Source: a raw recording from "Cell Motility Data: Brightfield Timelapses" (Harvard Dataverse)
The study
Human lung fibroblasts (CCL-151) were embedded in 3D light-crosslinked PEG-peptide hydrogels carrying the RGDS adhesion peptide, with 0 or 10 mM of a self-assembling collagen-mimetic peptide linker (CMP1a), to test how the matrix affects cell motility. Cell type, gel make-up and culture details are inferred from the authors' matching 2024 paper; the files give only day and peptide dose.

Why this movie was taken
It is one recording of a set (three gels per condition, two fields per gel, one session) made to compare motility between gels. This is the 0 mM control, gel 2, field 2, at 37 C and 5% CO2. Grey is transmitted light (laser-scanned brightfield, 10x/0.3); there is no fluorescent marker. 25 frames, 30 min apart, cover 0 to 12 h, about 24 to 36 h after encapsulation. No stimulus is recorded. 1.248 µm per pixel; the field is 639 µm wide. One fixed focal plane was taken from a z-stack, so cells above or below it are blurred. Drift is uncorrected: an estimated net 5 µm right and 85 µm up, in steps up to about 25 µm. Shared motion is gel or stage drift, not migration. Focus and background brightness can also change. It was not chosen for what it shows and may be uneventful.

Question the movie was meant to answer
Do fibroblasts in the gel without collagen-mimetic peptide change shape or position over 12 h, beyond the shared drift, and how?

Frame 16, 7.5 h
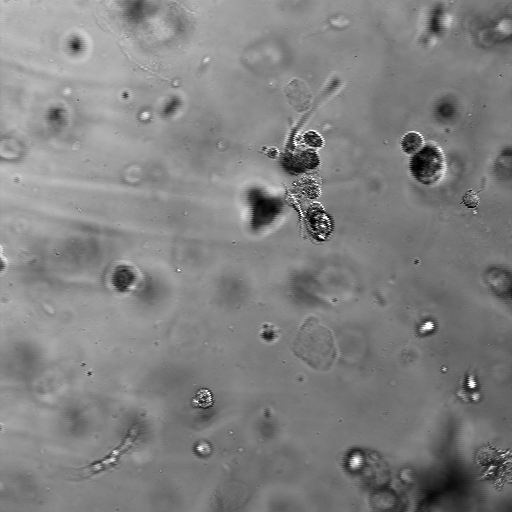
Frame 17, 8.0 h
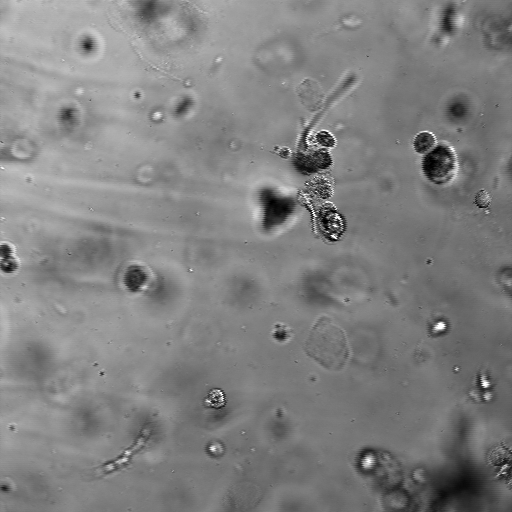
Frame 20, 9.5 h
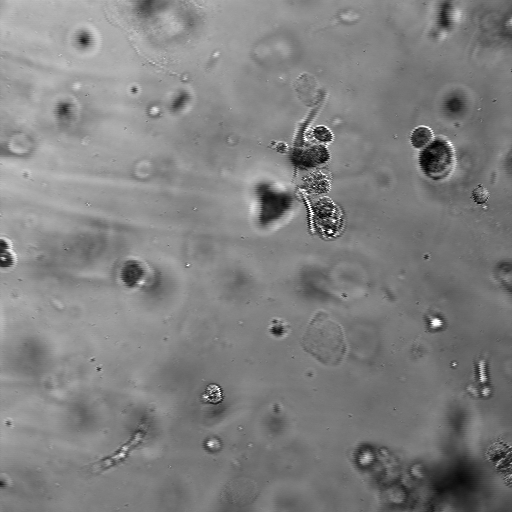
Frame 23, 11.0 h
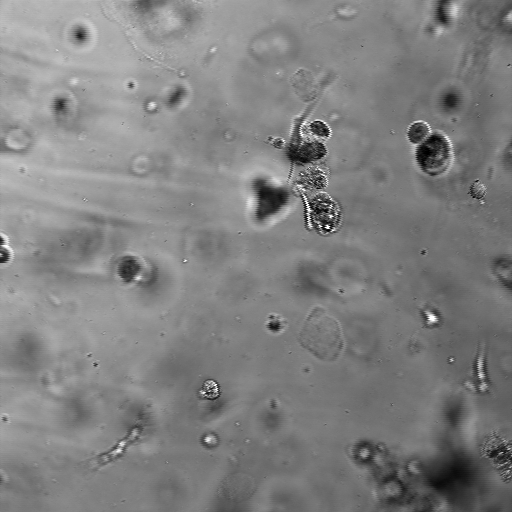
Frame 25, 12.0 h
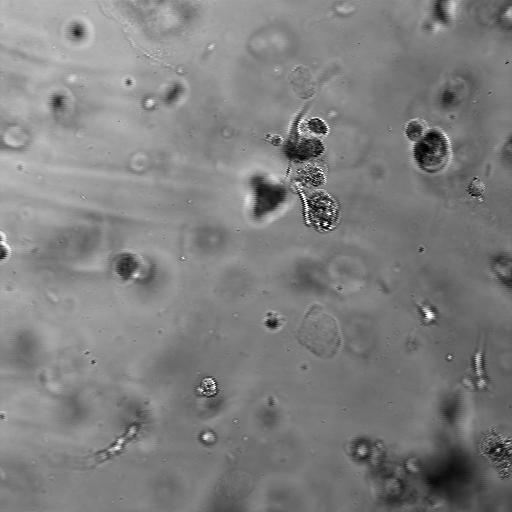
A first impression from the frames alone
A streaked cell reaches out, leaves its neighbour and compacts against another body. Seen: a faint streaked edge at 9.5 h lengthens through 11.0 h, separates from the corner cell by 11.5 h and is a compact oval overlapping the dark body at 12.0 h, its centre shifted about 40 µm in an hour. Known: elongation, translocation and rear release mark fibroblast migration in degradable gels. Inference: this is probably the field's fastest net movement. It is much faster than the sharp cell's tip growth, so it may travel along an interface, defect or already opened path.

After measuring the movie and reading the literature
A blurred gel cell stretches, then shifts forward
In the last two and a half hours one blurred cell stretches out from the corner of the field, clears its rear and shifts about 40 micrometres in an hour, ending as a compact oval that overlaps another blurred body, which looks like ordinary fibroblast crawling and resembles single cells seen in three of four sister movies.

What cannot be tested comes first: only one focal plane is published, so it cannot be proved that the blurred object is one cell, and contact with the dark body cannot be judged.

Fibroblasts in a degradable gel move in steps: the front extends and grips, the body contracts, the rear lets go. One blurred object at the upper right looks like this. After drift was removed against local landmarks, a kymograph from the corner cell to the dark body shows a textured edge creeping forward from about 6-7 h, lengthening to 11.0 h, then shifting as a whole by 12.0 h. The texture centroid moves about 16 µm between 9.5 and 11.0 h and about 40 µm in the last hour. The same detector finds nothing in the corridor in frames 14-18. Seven of eight low-texture windows stay far below the signal; the eighth shows a comparable area of change, so it is the travel, not the area, that carries the case. Between 11.0 and 11.5 h the zone behind empties. Nearby specks stay in focus. The description therefore holds, except that the creep starts earlier and "against another body" is overlap: the dark core moves about a pixel or less. A faint ring remains at the origin, so which cell left is inferred.

The behaviour is not special. In two other 0 mM fields, single in-focus cells travel 76 µm in 2.5 h and 123 µm in 4 h. In one 10 mM field a blurred elongated cell steps about 37 µm in 30 min and rounds up beside a cluster. Thus 3 of 4 opened movies hold a comparable translocation, by one chosen cell each; in the fourth a cell only draws its rear away slowly.

The proposed hidden path is unsupported: no track is visible, and other cells match the speed. Elastic recoil was tested with specks near the route, which moved about 1 µm or less, no more than distant ones; they may lie at another depth. "Fastest in the field" is not established: other places change more, and speeds were not counted. The sharp cell's tip grows at about half this speed but shortens by about 56 µm in one interval.

Front extension, attachment, contraction and rear-end release are in print for human dermal fibroblasts in degradable RGD PEG gels (PMC3857815). Slingshot recoil (PMC6414652) and interface guidance (PMC10980809) are known elsewhere. The source paper could not be read; the record does not mention the event. Conclusion: a real movement, most likely ordinary migration, with nothing left as new.

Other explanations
1. Two cells at different depths, one leaving and one entering focus: about 9%. For: single blurred plane, ring left at the origin. Against: the signal moves continuously over six frames. Not excluded.
2. Drift, tilt or focus change: under 2%. Against: residual 0.3 px or less; specks steady.
3. Slingshot recoil of stretched gel: about 3%. Tested as far as possible: 17 of 19 specks could be followed from frame 21 to 25; the 5 within 35 µm of the line and not beyond the dark body region (along 71-135 µm) moved at most about 0.9 px (1.1 µm), and specks farther off moved as much. No local recoil is seen. The specks are in the sharp plane, not necessarily that of the mover, so a recoil confined to its depth, or one that fully relaxed between frames, is not excluded.
4. An interface, defect or opened path, as the reader proposed (may coexist with the main reading, so it is not part of the sum): about 10%. For: straight route. Against: no track or earlier traveller along it; the speed does not require one, since other cells match it.
5. Division with one daughter leaving: about 3%. Linked cells do separate in other3 frames 9-16, but no rounding or symmetric pair is seen here.

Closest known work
Nearest: PMC3857815 (passages read). Human dermal fibroblasts in MMP-degradable RGD PEG gels migrate by front extension, attachment, cell body contraction and rear-end release (Fig. 3A caption). Same: cell class, gel class, sequence. Differs: dermal cells, 15 min steps, interacting cells excluded from tracking. Left as new: nothing beyond one blurred example in lung fibroblasts.
PMC6414652 (passages read): slingshot migration, recoil distance 58.7 ± 21.3 µm. Same: stagnant extension then a fast step. Differs: fibrous matrix, measured matrix recoil.
PMC10980809 (passages read): interface-guided rapid 3D migration, fitted speed 38 µm/h along the primary axis. Same: speed. Differs: engineered bicontinuous gel, meniscal cells; no interface is shown here.

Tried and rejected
A check: difference-energy segmentation merged the mover with intensity changes of the dark body; replaced in a check.
A check: two of its control windows, (60,290) and (200,300), overlap the moving central cell and are not noise estimates; replaced by low-texture windows, one of which was not quiet.
'Fastest in the field': not established. The 1 h change map lists 22 peaks including field edges; the mover's two (5.6 and 5.2) are exceeded by nine others, among them the sharp pair (13.9), the central cluster and lower-right objects. That measures change, not displacement, and no census of speeds was made. In the lower-right crop, cells lengthen over hours and no quicker whole-cell step was noticed by eye.
'Much faster than the sharp cell's tip growth': by eye the tip advances about 45 µm in frames 13-18 (about 18 µm/h), so roughly twofold; the tip then retracts about 56 µm within one interval, so fast shortening is not special to the blurred cell.
Displacement of the dark body on arrival: not found. Gel recoil near the path: not found.

